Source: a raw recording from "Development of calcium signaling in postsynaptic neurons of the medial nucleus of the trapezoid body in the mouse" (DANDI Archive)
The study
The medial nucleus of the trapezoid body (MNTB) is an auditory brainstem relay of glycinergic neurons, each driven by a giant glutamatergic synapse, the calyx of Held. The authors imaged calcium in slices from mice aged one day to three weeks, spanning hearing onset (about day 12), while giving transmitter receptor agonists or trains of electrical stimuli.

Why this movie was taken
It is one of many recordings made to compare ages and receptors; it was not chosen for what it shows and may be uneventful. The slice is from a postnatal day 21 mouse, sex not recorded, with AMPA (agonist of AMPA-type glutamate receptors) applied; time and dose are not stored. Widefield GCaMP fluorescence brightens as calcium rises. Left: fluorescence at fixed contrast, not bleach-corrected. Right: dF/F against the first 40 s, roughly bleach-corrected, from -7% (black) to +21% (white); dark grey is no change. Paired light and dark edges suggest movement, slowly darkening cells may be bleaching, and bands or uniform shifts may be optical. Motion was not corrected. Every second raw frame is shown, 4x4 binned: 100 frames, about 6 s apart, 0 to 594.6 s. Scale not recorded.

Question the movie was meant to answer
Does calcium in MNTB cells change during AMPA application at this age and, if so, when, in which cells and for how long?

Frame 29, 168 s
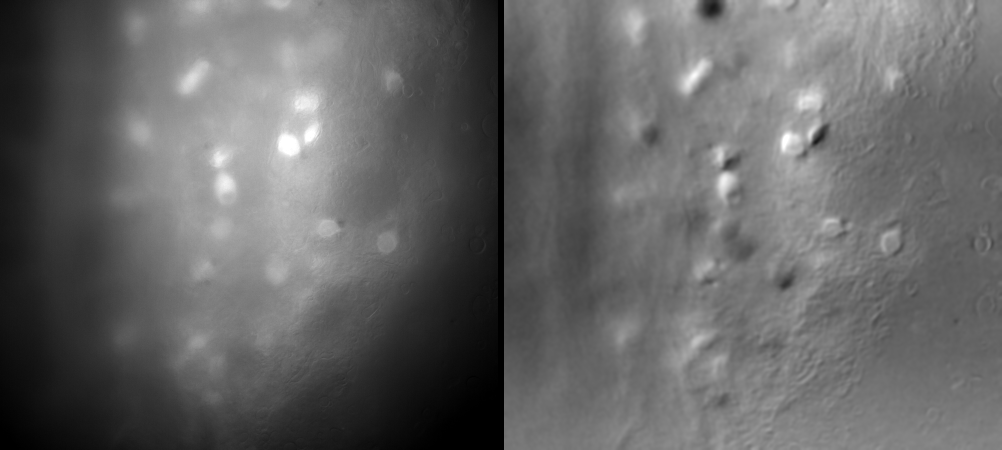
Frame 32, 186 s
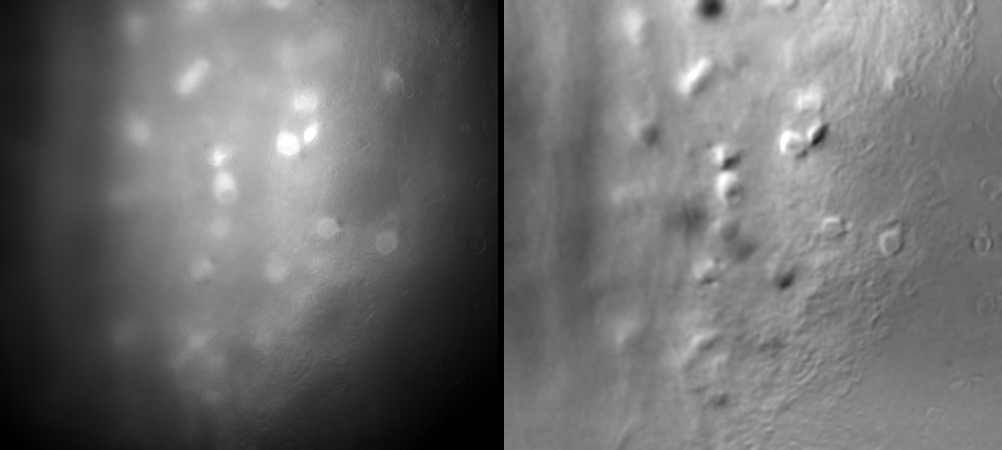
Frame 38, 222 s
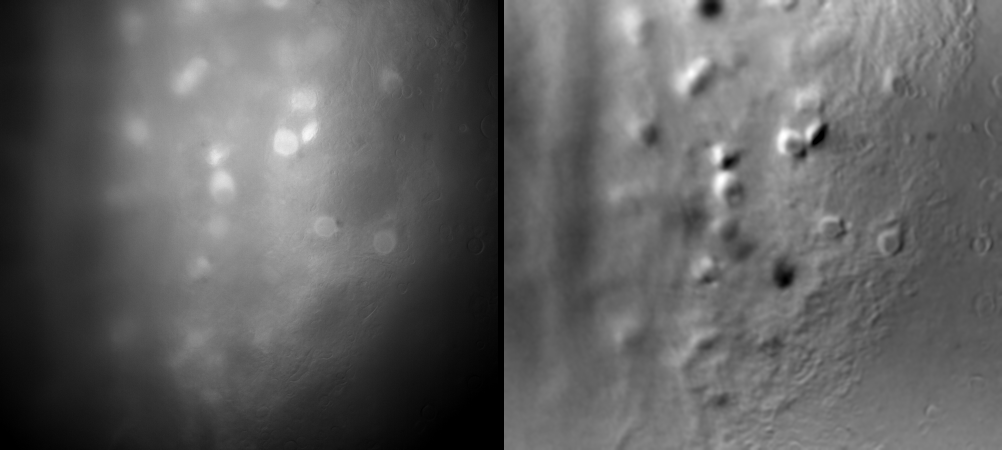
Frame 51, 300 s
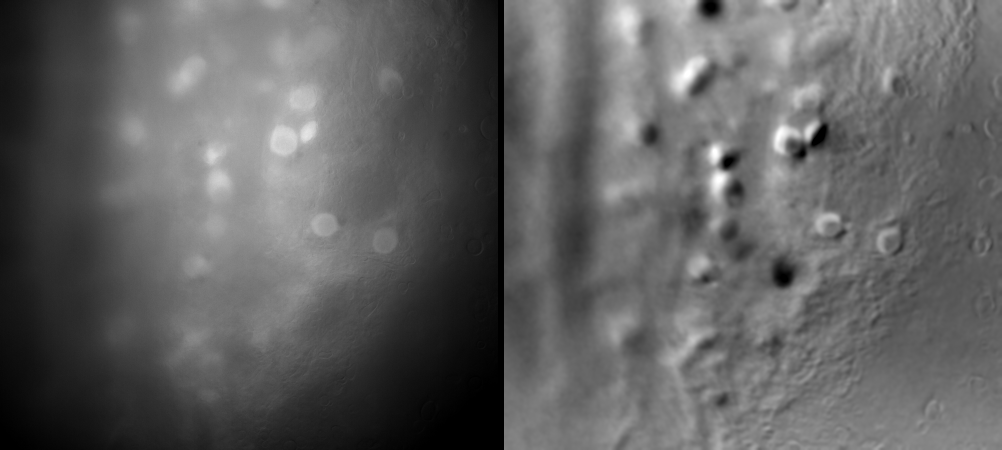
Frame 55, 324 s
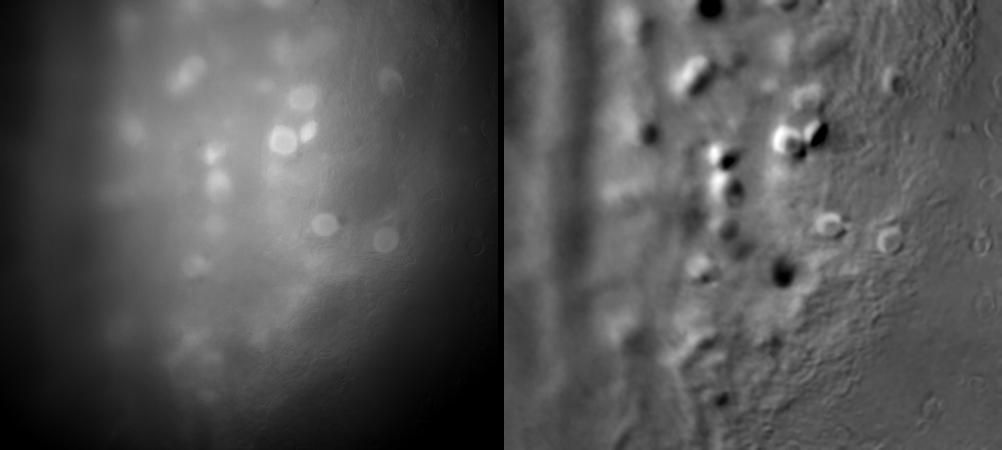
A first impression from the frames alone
Somata enlarge as calcium wanes and do not shrink back. Frames: outlines stay stable until the response, then widen from about 168 s. The notes put the rounded cell at over a fifth more radius by 222 s and the elongated cell at over half more width by 300 s. The spindle-shaped right-hand soma becomes a disc. Calcium falls over the same minutes but size does not recover. Inference: sodium and chloride enter with water during sustained AMPA current, and this volume load outlasts the calcium load. A focal plane moving toward each cell's equator contributes to an unknown degree. A size change that outlives the calcium signal is not part of the study question and would also distort its dF/F traces.

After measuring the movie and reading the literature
Some auditory neurons widen after AMPA calcium peak
In two brainstem slice recordings from one three-week-old mouse given AMPA, all five cell bodies whose edges stayed about equally sharp grew 13 to 31% wider in the two minutes after their calcium peaked, which suggests that they took up water, though no depth scan or drug-free control was available to prove it.

The decisive tests are missing: there is no z-stack, structural marker, vehicle movie or blocker movie here. What can be said is about outlines, not proven volume.

In the main movie, three of three hand-seeded somata keep a steady outline for about 150 s, brighten from frame 27, peak at frames 29-30, and then widen over the next two minutes. At the calcium peak their radius is up 2-4%; over frames 46-52 it is up 24-31%. An angular soma rounds into a disc.

Focus is the serious rival. A plane moving toward a cell's equator widens its outline, and some depth change did occur: texture beside the crisp cells matches less well across the growth period than before it (0.61-0.62 against 0.76-0.79), and new somata appear late. Against this as the main cause, edge width changes by at most 9% in the three cells, one was already a disc, earlier drift left all three flat, and onset follows the calcium rise. Field stretch is 0.3% or less. Display processing could not create it.

The claim that cells do not shrink back is not established. The two crisp cells read x1.16-1.20 late, when blurred; only the rounded one stays at x1.34-1.37. Calcium has fallen only partly in one of them. Two of the four cells named by the first reader were not measured cleanly and one not at all.

Across P21 AMPA movies, 8 of 12 followed cells exceed x1.10, but only 5 of 12 with edges unchanged, in 2 of 4 movies that share a subject id. Elsewhere one cell is probable and the rest blur. Under electrical stimulation 0 of 2 cells widen at matched frames, though one reaches x1.07 by the end of that short movie. At P8, 0 of 4 widen despite brightening 35-69%. This suggests widening does not simply follow calcium, but one young slice with less crisp cells cannot establish an age effect.

The best explanation is agonist-driven swelling, with sodium, chloride and water entry as an untested mechanism. Spreading depolarisation is also untested.

The parts of the source paper read do not discuss cell size. Swelling by glutamate agonists is known: NMDA raises cultured neuron perimeter by 30%, and NMDA or domoic acid swells neurons in slices. What remains new is the MNTB cell type and the timing against calcium in the same cells. If real, fixed regions on widening cells would distort late dF/F.

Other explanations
1. Depth shift toward cell equators as the main cause: about 17%. For: the tissue moves; texture correlation beside R1/R2 drops to 0.61-0.62 from frame 27 to 51, against 0.76-0.79 from frame 1 to 27; new somata appear by frames 81-100; a darker centre within a ring could also be the equator coming into view; R1 and R2 later blur and shrink, as cells passing through focus would. Against: three cells widen together with edges little changed; R2 is a disc from the start; earlier drift left radii flat; timing follows calcium onset.

2. Brightness, saturation or halo: about 2%. Most widening occurs after the brightness peak; almost no saturation by frame 37.

3. Stretch of the field: about 1%. Fitted in-plane strain is 0.3% or less from frame 27 to 51 in the main movie. Local residual movement does rise (0.49 to 0.88 px), and rec_16244187 shows up to 0.8%, still too small.

4. Spreading depolarisation triggered by AMPA, as the cause of real swelling: not excluded and not tested.

5. Phototoxicity or slice decline: disfavoured by timing, but no vehicle movie exists and the electrical movie lasts only 193 s.

6. Processing: 4x4 binning, every-second-frame sampling, 8-bit display and gamma could not make three outlines grow progressively. These are single-plane widefield images, not projections or averages, but out-of-focus light does contribute.

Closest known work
Nearest opened: PMC3758302 (keyword passages). Cultured cortical neurons enlarge within minutes of NMDA; perimeter +30 +/- 10% over 20 cells; some recover after washout. Same: agonist, minutes, similar size change. Differs: NMDA, culture, brightfield.

PMC8536653 (opened at keyword passages): review; NMDA or domoic acid swells neurons in slices without spreading depolarisation, and blocking SLC26A11 reduces NMDA swelling. Differs: not MNTB, not bath AMPA.

PMC10471688 (not opened; abstract): SLC26A11 chloride entry and neuronal swelling in hypoxia.
PMC11423184 (not opened; abstract): SWELL1-dependent neuronal swelling.
PMC3694961 (not opened; abstract): maturation of Na/K-ATPase and energy markers in superior olivary neurons; background only.

Left as new: the cell type (MNTB), and widening timed against calcium in the same cells. Eight searches found no paper on soma swelling in MNTB neurons; the search covers titles and abstracts only.

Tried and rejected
Automatic blob tracking in all movies mixed cells with debris and jumped between neighbours, so hand-seeded cells with overlays were used; hand seeding favours crisp cells. The fit fails on blurred cells: a P8 cell falls to x0.82, another reaches x1.13 late, a P21 cell falls to x0.77, so late values in blurred cells were not used. Cumulative registration suggested the left side moved about 7 px more than the right; the strain fit did not support uniform stretch, so expansion of the slice is not claimed. Two script errors were fixed and rerun in checks. An earlier draft said cells are smallest when brightest; that was wrong, since they are 2-4% above baseline at the calcium peak.

